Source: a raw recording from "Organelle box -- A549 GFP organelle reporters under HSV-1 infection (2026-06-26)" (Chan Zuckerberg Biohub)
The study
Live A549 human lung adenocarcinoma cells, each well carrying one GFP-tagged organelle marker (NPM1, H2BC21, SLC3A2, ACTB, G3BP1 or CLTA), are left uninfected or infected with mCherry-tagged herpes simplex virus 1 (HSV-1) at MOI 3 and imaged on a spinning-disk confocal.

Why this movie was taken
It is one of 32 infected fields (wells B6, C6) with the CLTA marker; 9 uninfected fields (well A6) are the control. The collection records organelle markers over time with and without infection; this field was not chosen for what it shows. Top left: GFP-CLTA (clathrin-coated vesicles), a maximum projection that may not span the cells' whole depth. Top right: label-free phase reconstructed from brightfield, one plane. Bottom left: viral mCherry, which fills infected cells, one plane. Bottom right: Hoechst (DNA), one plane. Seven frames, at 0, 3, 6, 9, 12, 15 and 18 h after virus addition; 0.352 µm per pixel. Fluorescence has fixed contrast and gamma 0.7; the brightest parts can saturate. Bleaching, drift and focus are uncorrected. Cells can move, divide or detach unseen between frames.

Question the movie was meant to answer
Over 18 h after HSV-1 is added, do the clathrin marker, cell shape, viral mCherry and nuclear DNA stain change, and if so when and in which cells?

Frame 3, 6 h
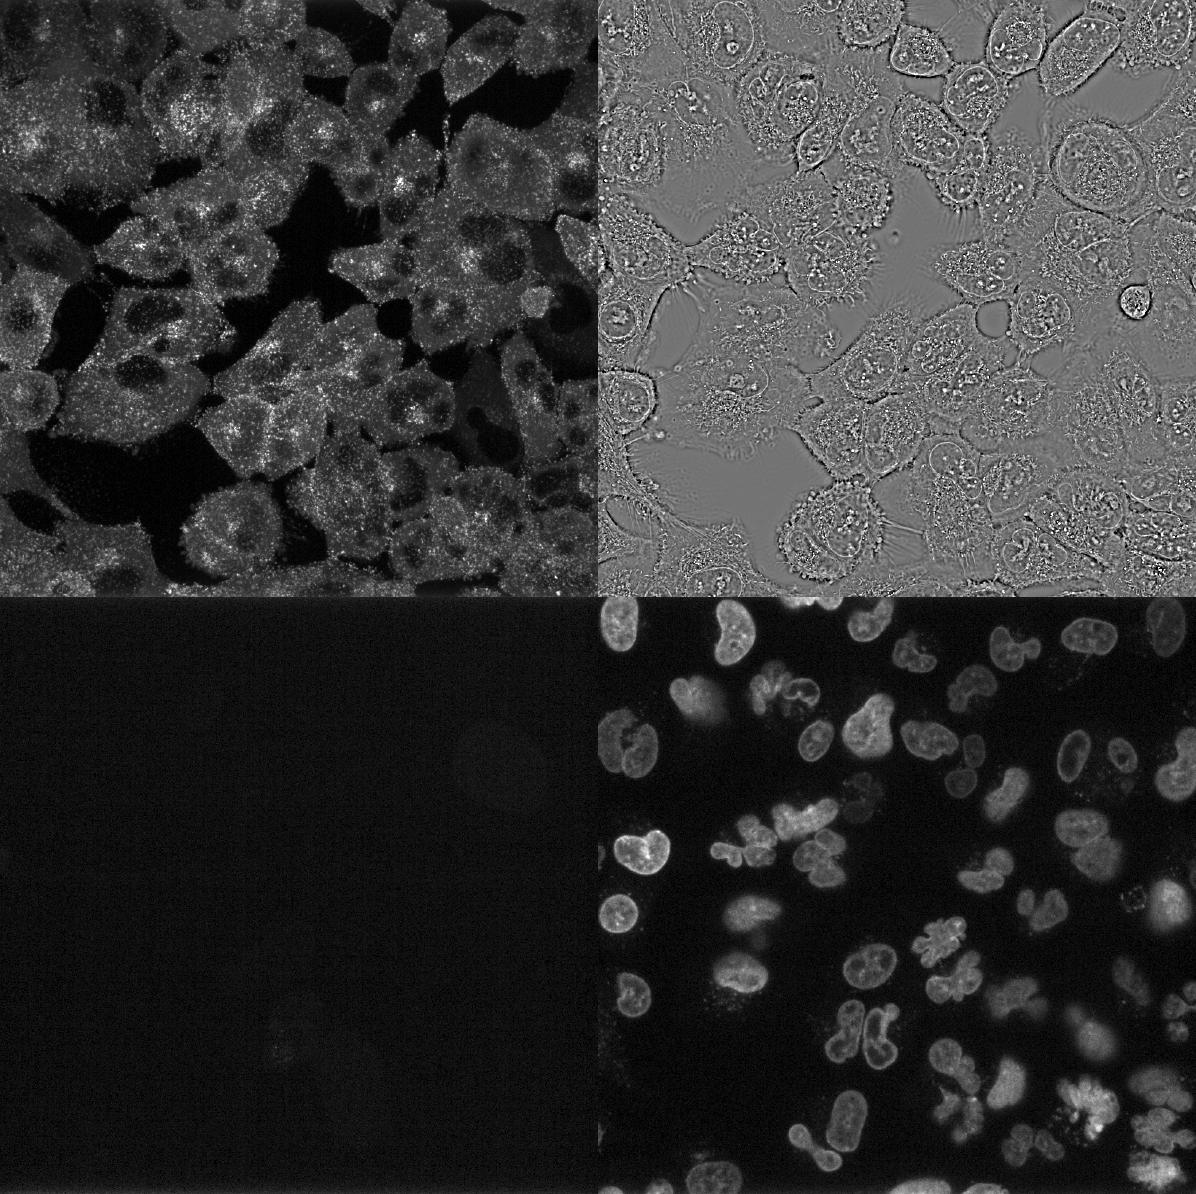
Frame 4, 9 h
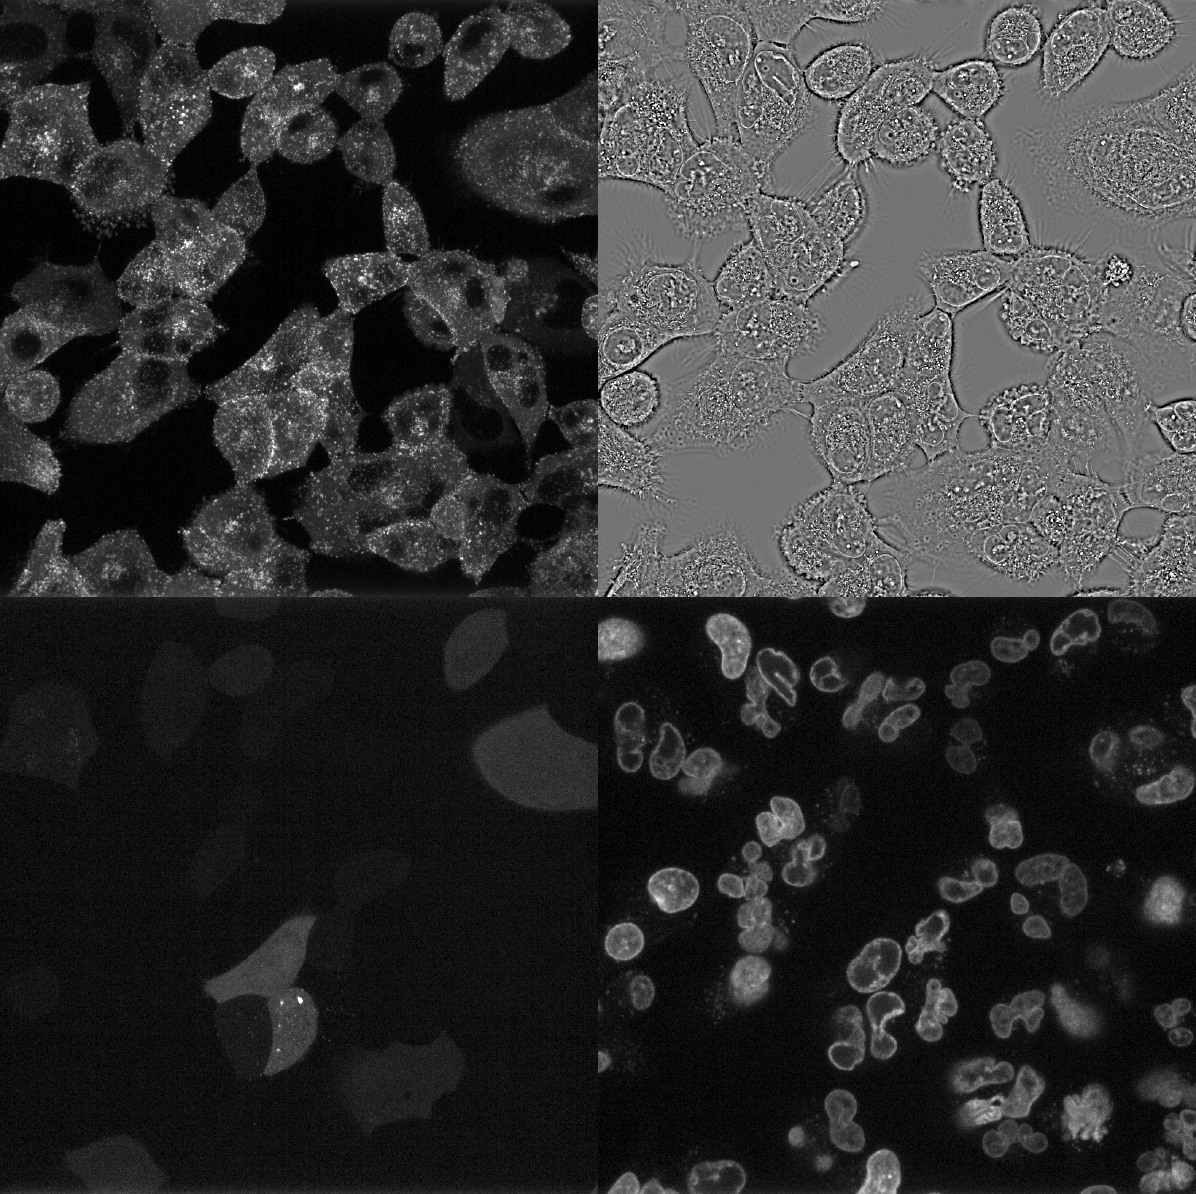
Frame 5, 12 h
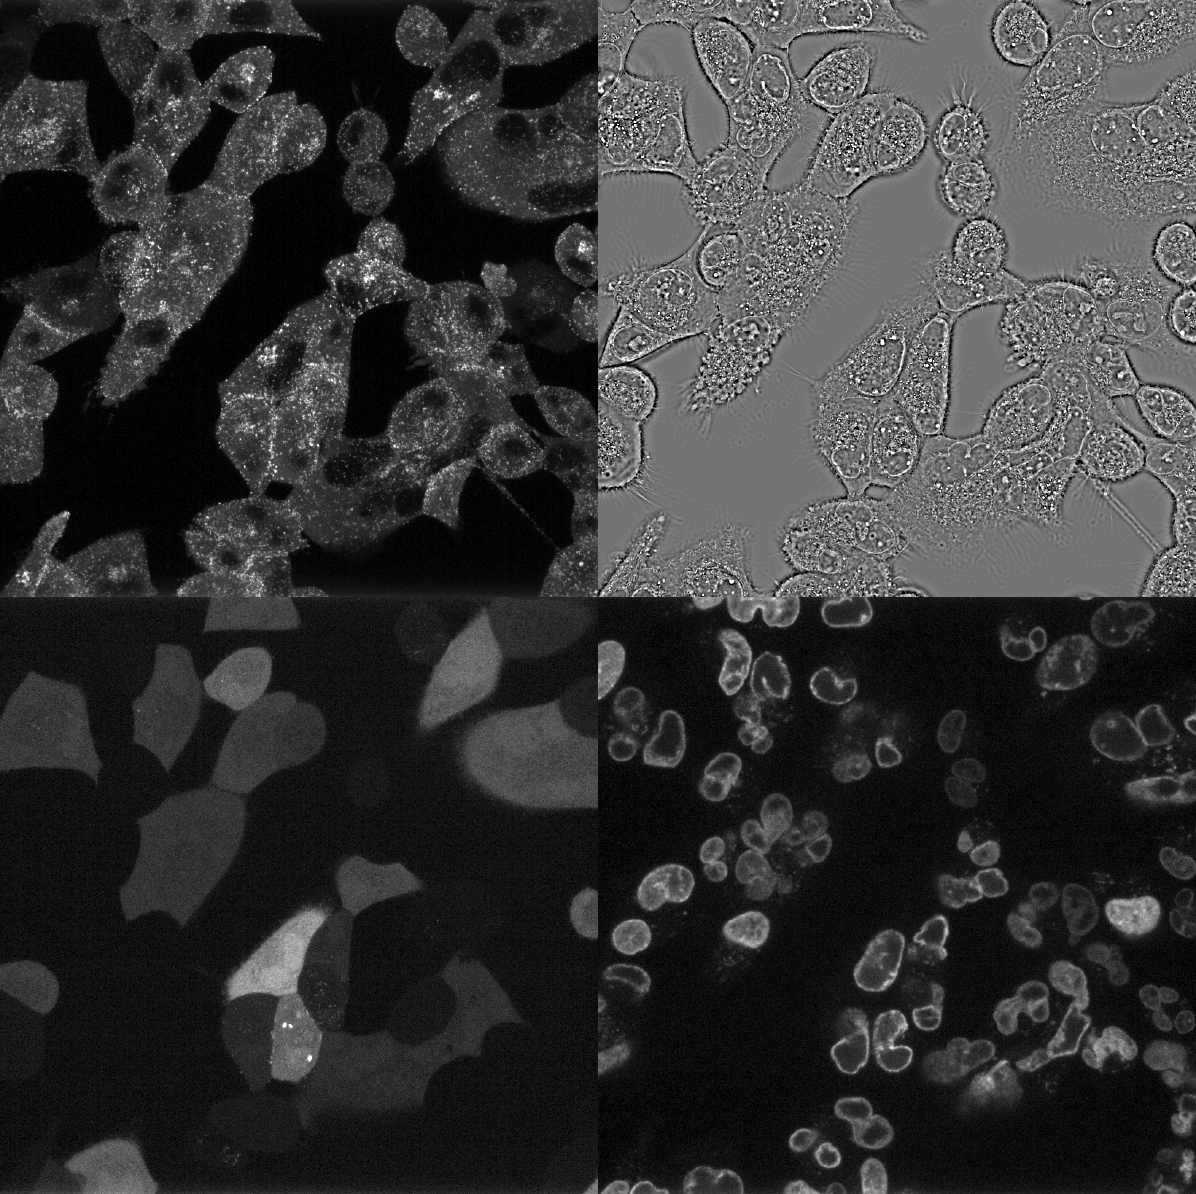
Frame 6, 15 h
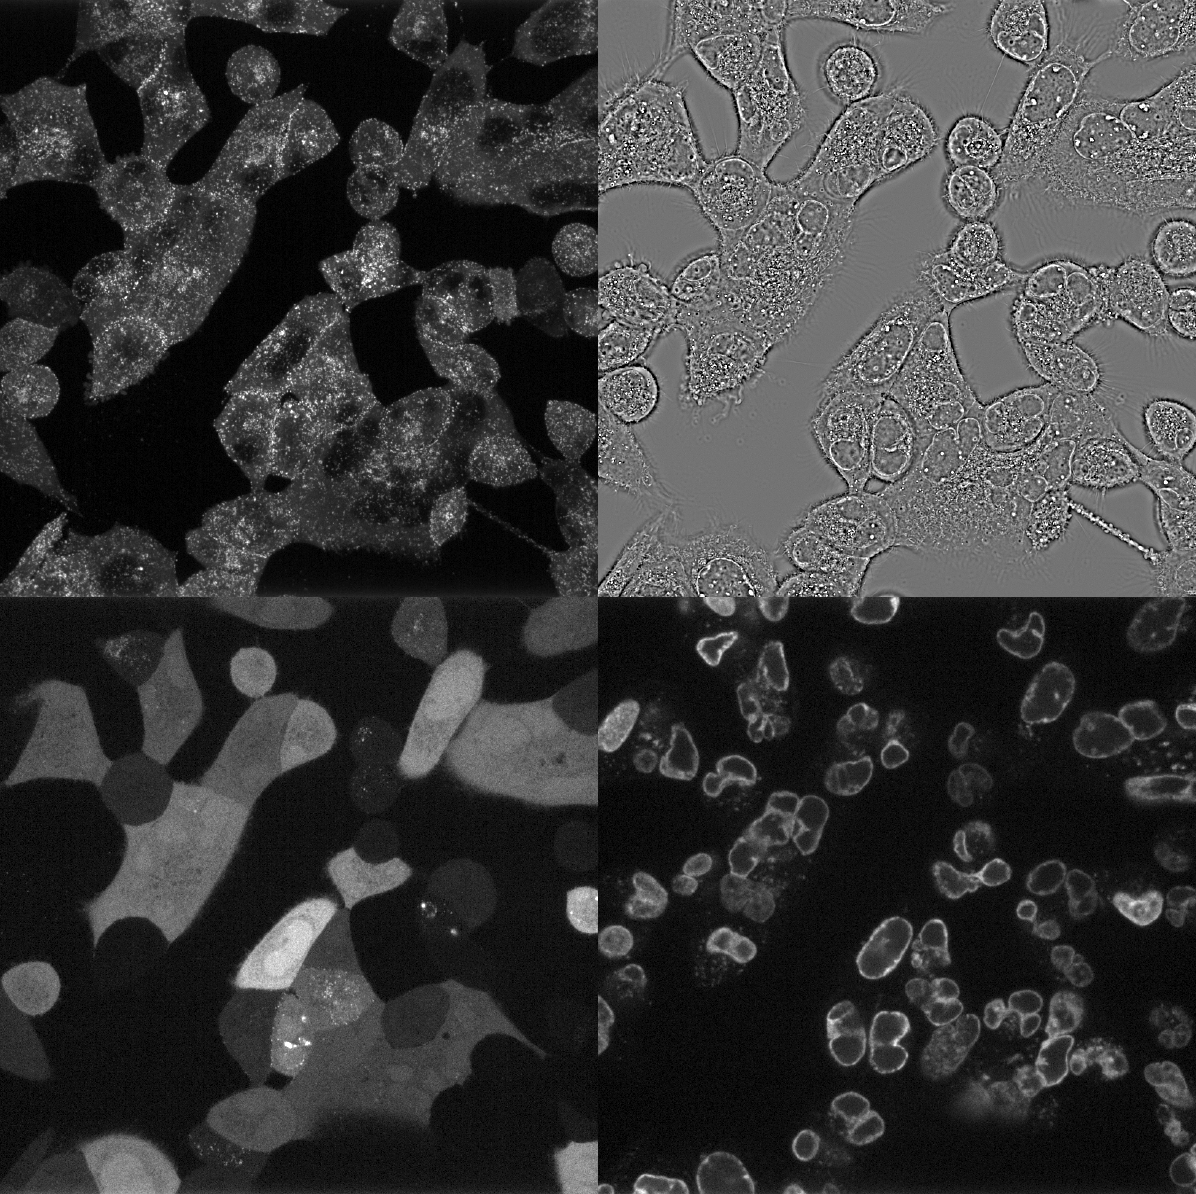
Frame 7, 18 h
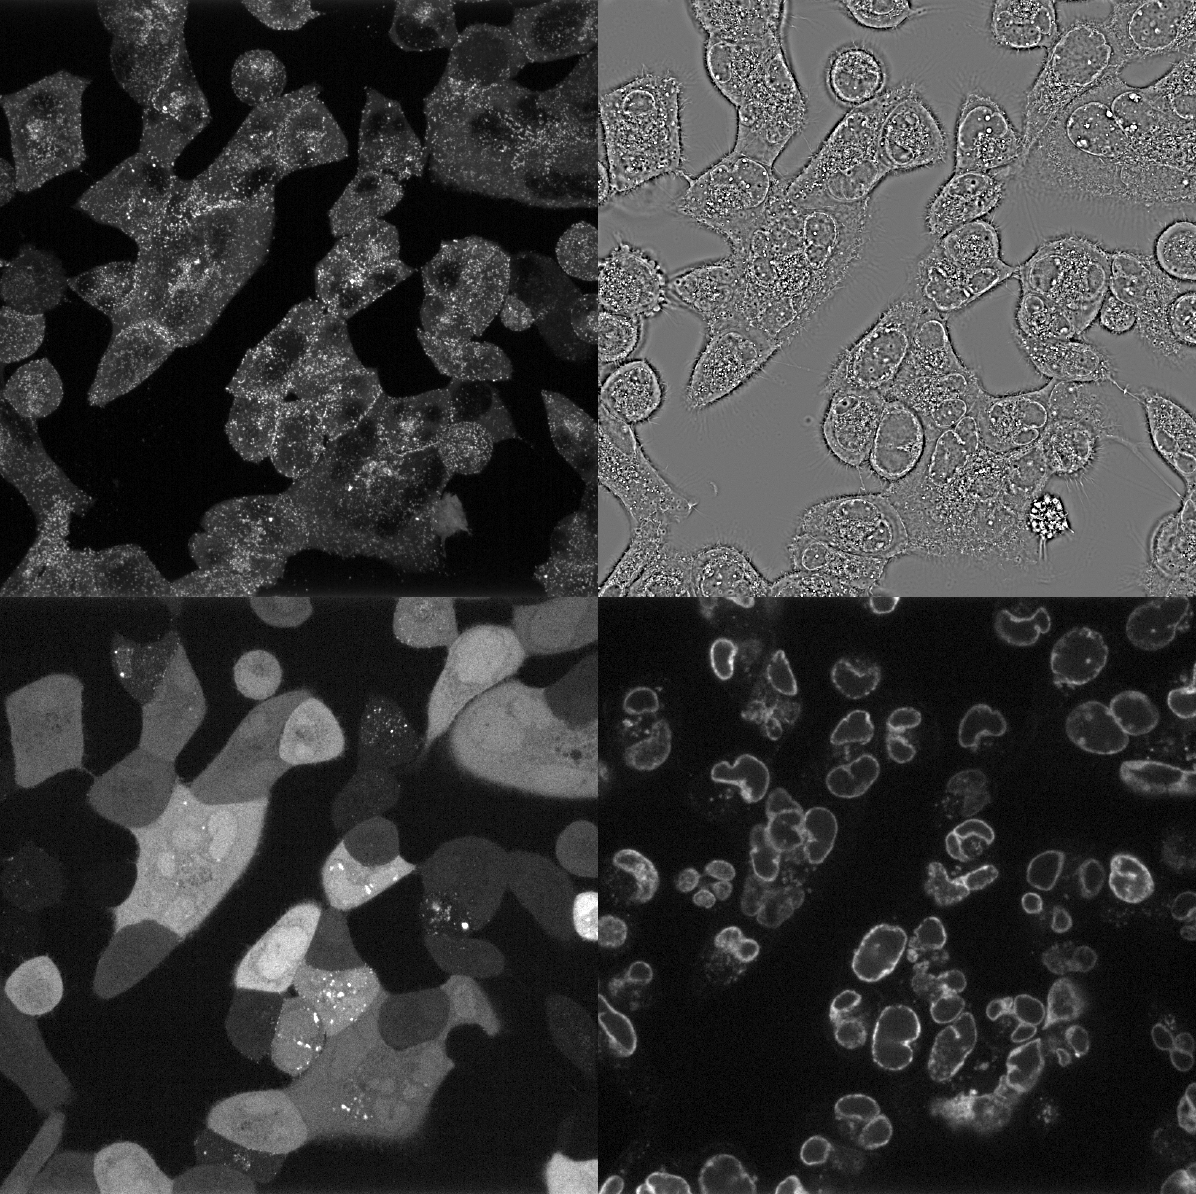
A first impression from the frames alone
A multinucleate body with even mCherry forms between 9 and 12 h, yet its border with dimmer neighbours stays sharp. Seen: at 9 h only one or two cells of this group held faint mCherry beside negative neighbours. At 12 h one broad body with many nuclei is evenly filled and shows no clathrin-lined boundary inside. By 18 h it brightens strongly, while intensity steps to adjoining cells persist. Known: HSV-1 glycoproteins can fuse cells, but syncytia are rare with wild-type virus. Inference: fusion was local and stopped at certain borders, so some pairs may be fusion-competent and others not. Many A549 nuclei were already lobed, so a pre-existing multinucleate cell that switched on late is the main alternative.

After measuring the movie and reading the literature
Some herpes-infected lung cells merge, touching neighbours do not
In one group of infected lung cells, at least two cells that looked separate at 9 hours appear to have merged by 12 hours into one body with evenly spread red viral dye, while all four neighbours measured kept sharp borders with it until 18 hours.

HSV-1 carries its own fusion machinery, and some strains make infected cells merge into syncytia. The first reader saw one such body form between 9 and 12 h and thought fusion stopped at certain borders. Decisive tests, a membrane marker, denser frames and a fusion block, cannot be run on these files.

The event is there, one traced in this movie. At 9 h the group left of centre is several outlined cells. B and C hold mCherry (15.6, 9.1); A, D and E are near background (1.9-3.0). At 12 h one body of about 1,440 µm² encloses several nuclear lobes with even mCherry, equal in nuclei and cytoplasm. Its CV is 5.6%; none of 3,200 comparison windows was at or below 6%, though that comparison is lenient.

The firmest claim is that A and B joined. Probably 3-4 cells took part, but this is inferred: B and C may already have been connected at 9 h, D and E show no clear wall, and clathrin peaks inside the body overlap those at borders. A multinucleate cell from the start is the main rival, since such cells occur at 0 h and in controls.

The borders are real: 4 of 4 last from 12 to 18 h. The upper-right pair goes from 99|125 to 539|250, so those cytoplasms did not mix. The bottom and top neighbours brighten late, behind a persistent step; the left one hardly brightens.

Imaging could not readily create this. mCherry is one plane, so its evenness is not made by projection; smoothing over 4 px cannot even out a body over 100 px long. Clathrin is a maximum projection, so overlap could hide or mimic a wall. Gaps of 3 h hide the moment of merging.

Field_B_6_12, the same well, shows a similar change (7.6 and 0.7 at 9 h; 26-31 at 12 h), and its border with a second body also lasts to 18 h: 5 of 5 borders in all, chosen because they were visible. I traced no event in well C6. Uninfected fields showed no merging by eye, but have no mCherry to test mixing.

That some pairs cannot fuse is untested. Chance, delay, late expression or poor contact would look alike, and the strain is not stated.

The record does not mention fusion. The nearest paper opened, PMC5962101, reports HSV-1 syncytia by 12 h and partner preferences in endpoint assays. What is left is a live A549 case with a few borders followed, from a search limited to open papers: a known kind of event, with a modest lead.

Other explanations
1. A multinucleate cell present from the start that switched on late, about 13%. For: such cells exist at 0 h and in controls; B-C and D-E are not clearly separate at 9 h. Against: A-B has an outline and a mCherry step at 9 h.
2. Cells A, D or E moved off or lay out of plane while B spread, about 5%. For: 3 h gaps. Against: many nuclear lobes lie inside the body, with interior mCherry equal to cytoplasm (0.99).
3. Equal expression in unfused cells, about 2%. Against: 0 of 3,200 windows as even, and no interior step.
Why borders persist: (a) chance or delay, not excluded; (b) late viral expression in the neighbour, fits top, bottom and left (about background at 12 h) but not upper right (125 v 99); (c) receptor loss on infected cells, untested; (d) poor contact or rounding, fits some neighbours but not the broad border in field_B_6_12.

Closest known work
Nearest: PMC5962101 (opened). HSV-1 syncytia in Vero and BHK21 cells: fusion rarely occurs in HSV-1 infection; gB, gK, UL20 and UL24 mutations cause it; with salubrinal, wild-type strains fuse by 12 h, more at higher MOI, suggesting infected cells prefer infected partners (gKsyn similar; gBsyn prefers uninfected). Same: multinucleate bodies by 12 h. Differs: endpoint assays; the passages read have no A549 cells and do not follow borders. What is left as new is a live A549 case with a few borders followed for 6 h.
PMC10892784 (opened passages): gB of syncytial strain ANG drives fusion; same process, no time-lapse in the passages read.
PMC8472851 (opened passages): review of gB and gK control of fusion.
PMC10950026 (opened, no matching passages; abstract only): gD downregulates nectin1 and excludes superinfection; a lead, not a test.
PMC2186317 (abstract only): UL20, gK and virus-induced fusion.

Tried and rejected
First automatic body outline leaked into the upper-right cell; recut with hand-placed lines.
First border fits were long, oblique or ran into other cells; repeated with shorter profiles, which narrowed the upper-right edge from 5.2/3.0 to 1.2/1.7 µm but widened the top edge from 1.0/2.4 to 3.3/2.7 µm. One 15 h fit in field_B_6_12 remains wide (6.5 µm).
A second merger, upper with lower part of the right body in field_B_6_12 at 12-15 h, is not supported: patches gave 70-80 v 58-60 at 12 h, but the border profile had no real step already then (91|82).
Window comparison is lenient: windows may include up to 10% gaps and several cells, which raises their CV. It also did not return any of the other large bodies by chance, probably because the shape seldom fits inside them, so it supports rarity only weakly.
The idea that mCherry-positive pairs never fuse was dropped: no full count of borders was made.

